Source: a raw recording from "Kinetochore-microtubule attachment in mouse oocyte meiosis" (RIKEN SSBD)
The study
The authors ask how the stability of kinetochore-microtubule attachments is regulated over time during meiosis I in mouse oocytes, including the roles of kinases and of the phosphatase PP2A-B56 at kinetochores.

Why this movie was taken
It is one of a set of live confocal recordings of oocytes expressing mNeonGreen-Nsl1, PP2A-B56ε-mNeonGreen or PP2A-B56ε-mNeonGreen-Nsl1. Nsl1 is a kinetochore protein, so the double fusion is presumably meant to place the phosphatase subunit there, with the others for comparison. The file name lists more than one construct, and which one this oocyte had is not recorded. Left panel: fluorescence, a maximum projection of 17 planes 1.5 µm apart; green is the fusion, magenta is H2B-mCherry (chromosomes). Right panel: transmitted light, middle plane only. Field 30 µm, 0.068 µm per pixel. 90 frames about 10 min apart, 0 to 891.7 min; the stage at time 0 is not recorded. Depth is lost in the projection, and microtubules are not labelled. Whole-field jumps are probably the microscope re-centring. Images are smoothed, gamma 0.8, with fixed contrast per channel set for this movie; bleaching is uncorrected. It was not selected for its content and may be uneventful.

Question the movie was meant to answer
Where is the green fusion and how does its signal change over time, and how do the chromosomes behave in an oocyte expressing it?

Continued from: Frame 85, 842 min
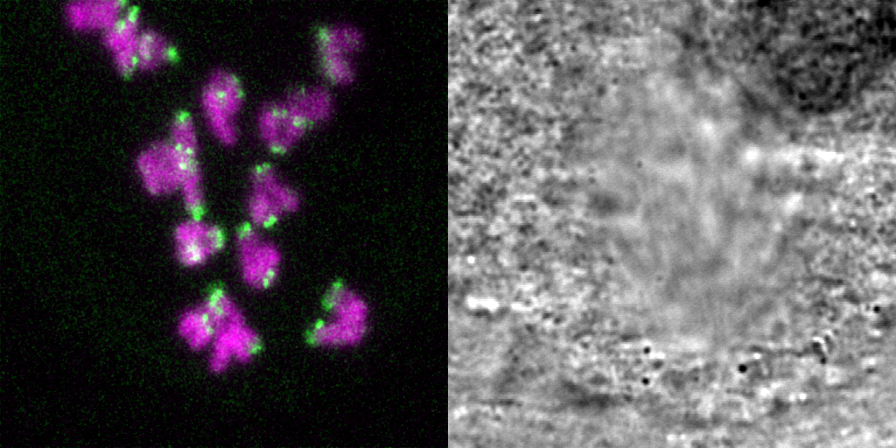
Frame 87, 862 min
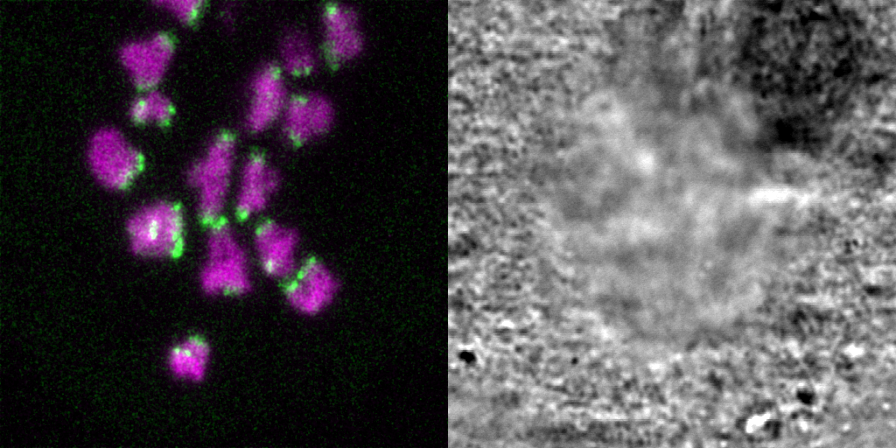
The oocyte is still in prometaphase I, about 11.2 hours after envelope breakdown, with a stretched central group and one-sided chromosomes around it. The long bivalent keeps its ends about 6 µm apart and now lies beside the roughly parallel triangular one.

The two-lobed lower body divides into two chromosomes by 852 min, confirming overlap. One has fusion puncta at its tip and base, about 4.5 µm apart, and is probably bioriented. The smaller one is left behind, yet its kinetochores face the group. A third chromosome closes in from the side, kinetochores leading, consistent with microtubule pulling.

By 862 min the inner kinetochores of four chromosomes lie within a few micrometres of each other, while left-hand chromosomes also face inward. An internal pole, perhaps in a multipolar array, could explain this, but a similar cluster dispersed earlier and depth is lost. The fusion persists; neither plate nor anaphase is evident.

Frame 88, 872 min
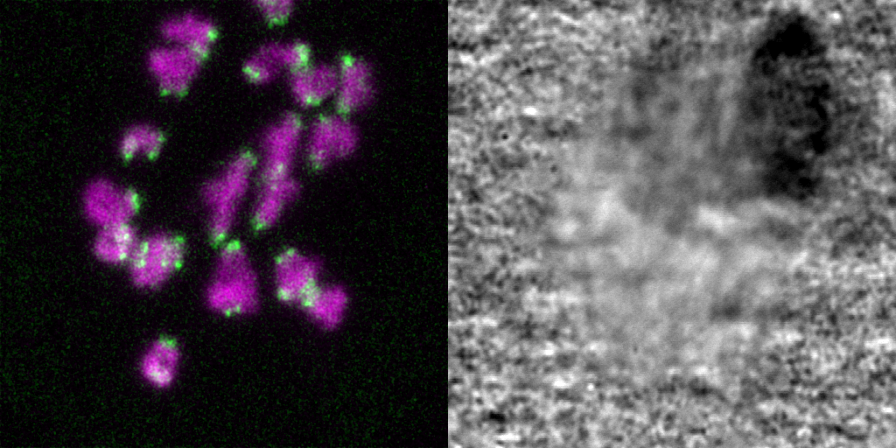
The oocyte is still in prometaphase I, about 11.4 hours after envelope breakdown, and its central chromosomes keep a shared direction of tension without forming a plate. The long bivalent still holds its ends about 6 µm apart. An upper body has closed in on the triangular one, giving a chain about 7.5 µm long with fusion puncta at its middle. Those inner puncta favour two bivalents meeting end to end over one extreme stretch.

A small body on the left bends into a U, with kinetochores at both tips pointing the same way and chromatin trailing behind. This is probably a bivalent pulled or held from one side, the opposite of biorientation.

The inner kinetochore cluster loosens slightly, although the long bivalent and the chromosome below it still touch tip to tip, so an internal pole remains only possible. The lower-right pair closes up, kinetochores between them. Fusion puncta persist, and no matched sets separate.

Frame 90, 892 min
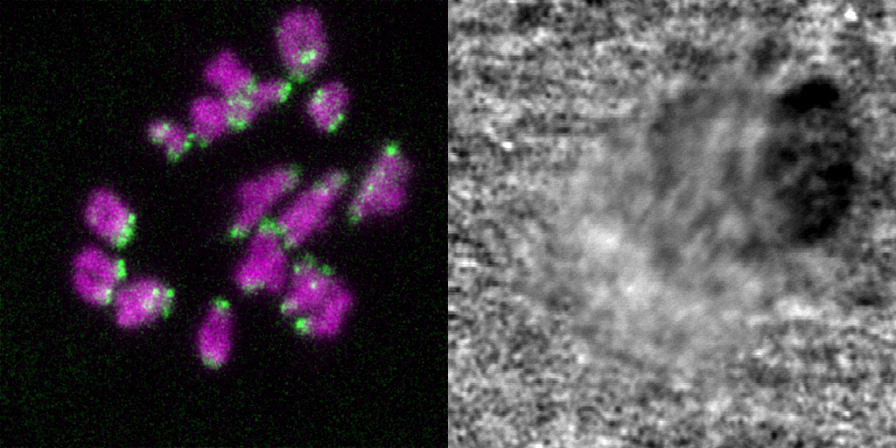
The oocyte ends the recording still in prometaphase I, about 11.6 hours after envelope breakdown, with stretched bivalents inside a loose ring of unaligned chromosomes. At 882 min the 7.5 µm chain resolves into a single bivalent about 5 µm long with no central puncta, supporting two bivalents meeting end to end at 872 min. By 892 min its ends lie about 5.5 µm apart, roughly parallel to the long bivalent and a third stretched one beside it. The two central axes turn together by about 20 to 25°, as if a shared microtubule array were rotating; the bands in transmitted light tilt too, but lie around a dark inclusion and cannot confirm this. In other mouse oocytes, a partly bipolar spindle stretches inner bivalents but not outer ones and delays or blocks anaphase (PMC12457643), so incomplete bipolarity could explain this layout.

The lowest body nears the group, its leading kinetochores now matched by puncta at its far end, while left-hand chromosomes still face inward from one side.

The fusion therefore passes from clustered nuclear foci to kinetochore puncta that dim and return. Local biorientation occurs without stable congression or anaphase; checkpoint arrest, over-stable attachment or phototoxicity could contribute, but the unknown construct prevents attribution.

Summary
Each bivalent holds two homologues together by chiasmata and cohesion, while microtubules pull on its kinetochores; opposing pulls should biorient it and align it. This oocyte starts in prophase I, with an intact nucleus and the fusion excluded from most of it except at a few foci on dense chromatin. The envelope breaks down between 190 and 200 min, chromatin collapses into one mass within about 20 min, and the foci split into about thirty kinetochore-like puncta by 240 min.

From about 260 min chromosomes disperse, and by 481 min many form an arc with kinetochores facing an organelle-poor zone, probably the spindle. They then repeatedly scatter and regather. From 681 min some slender bodies carry puncta at both tips, as stretched, bioriented bivalents would. A partial row forms at 802 min but is a crooked chain by 822 min. At 892 min roughly parallel stretched bivalents lie among chromosomes whose kinetochores face inward. No stable plate or anaphase is seen in about 11.6 hours after breakdown.

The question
The movie answers partly. Localisation is clear: the fusion is cytoplasmic with nuclear foci at 0 min, then marks kinetochore-like puncta at 240, 481, 681, 822 and 892 min. Puncta fade to little more than a third of their 481 min contrast by about 541 to 591 min and recover by 661 to 681 min, while H2B-mCherry on the chromosomes changes little. Bleaching or lasting loss therefore cannot explain the dip; optical blurring or temporary unloading could. Late puncta nearly saturate the display, so their rise is not a reliable measure.

Chromosome behaviour is also clear in outline: dispersal, some probable biorientation, failed collective alignment and no anaphase. Three other recorded oocytes of the set, also of unrecorded construct, broke down within about 40 min, aligned parallel bivalents and divided roughly 5.5 to 7 hours later. This oocyte therefore entered meiosis I later within its recording and failed where they succeeded. The cause is not answered: microtubules and phosphorylation are not shown, and no oocyte is an identified control, so targeted phosphatase cannot be blamed.

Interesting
1. About eight prophase foci become roughly sixteen just before envelope breakdown and about thirty puncta afterwards. Centromeres probably cluster with the fusion already loaded. Confidence is fairly high for clustering, low for function. Centromere staining before and after breakdown, with each construct, would test it.

2. Stretched bivalents coexist with chromosomes whose kinetochores all face one way; one bivalent stays mostly about 5.5 to 7 µm long from 771 min to the end. Tension may be set locally, by extra poles or a partly bipolar spindle, which in other mouse oocytes stretches inner bivalents but not outer ones (PMC12457643). Confidence is moderate for mixed attachment, low for spindle shape, because the curved bands in transmitted light lie around a dark inclusion and may be optical. Three-dimensional imaging of microtubules and pole markers, with cold-stable fibre assays, would test it.

3. Alignment is reversible, and anaphase never follows. Unattached or unstable kinetochores may sustain the checkpoint, but abnormal spindle organisation or poor oocyte health could also contribute. Phototoxicity is less likely as the sole cause, since other imaged oocytes of the set divided, although their light dose is not recorded. Confidence is high for the failed alignment, low for the cause. Mad2 imaging, a securin or cyclin B reporter, Mps1 inhibition and low-light controls would separate these.

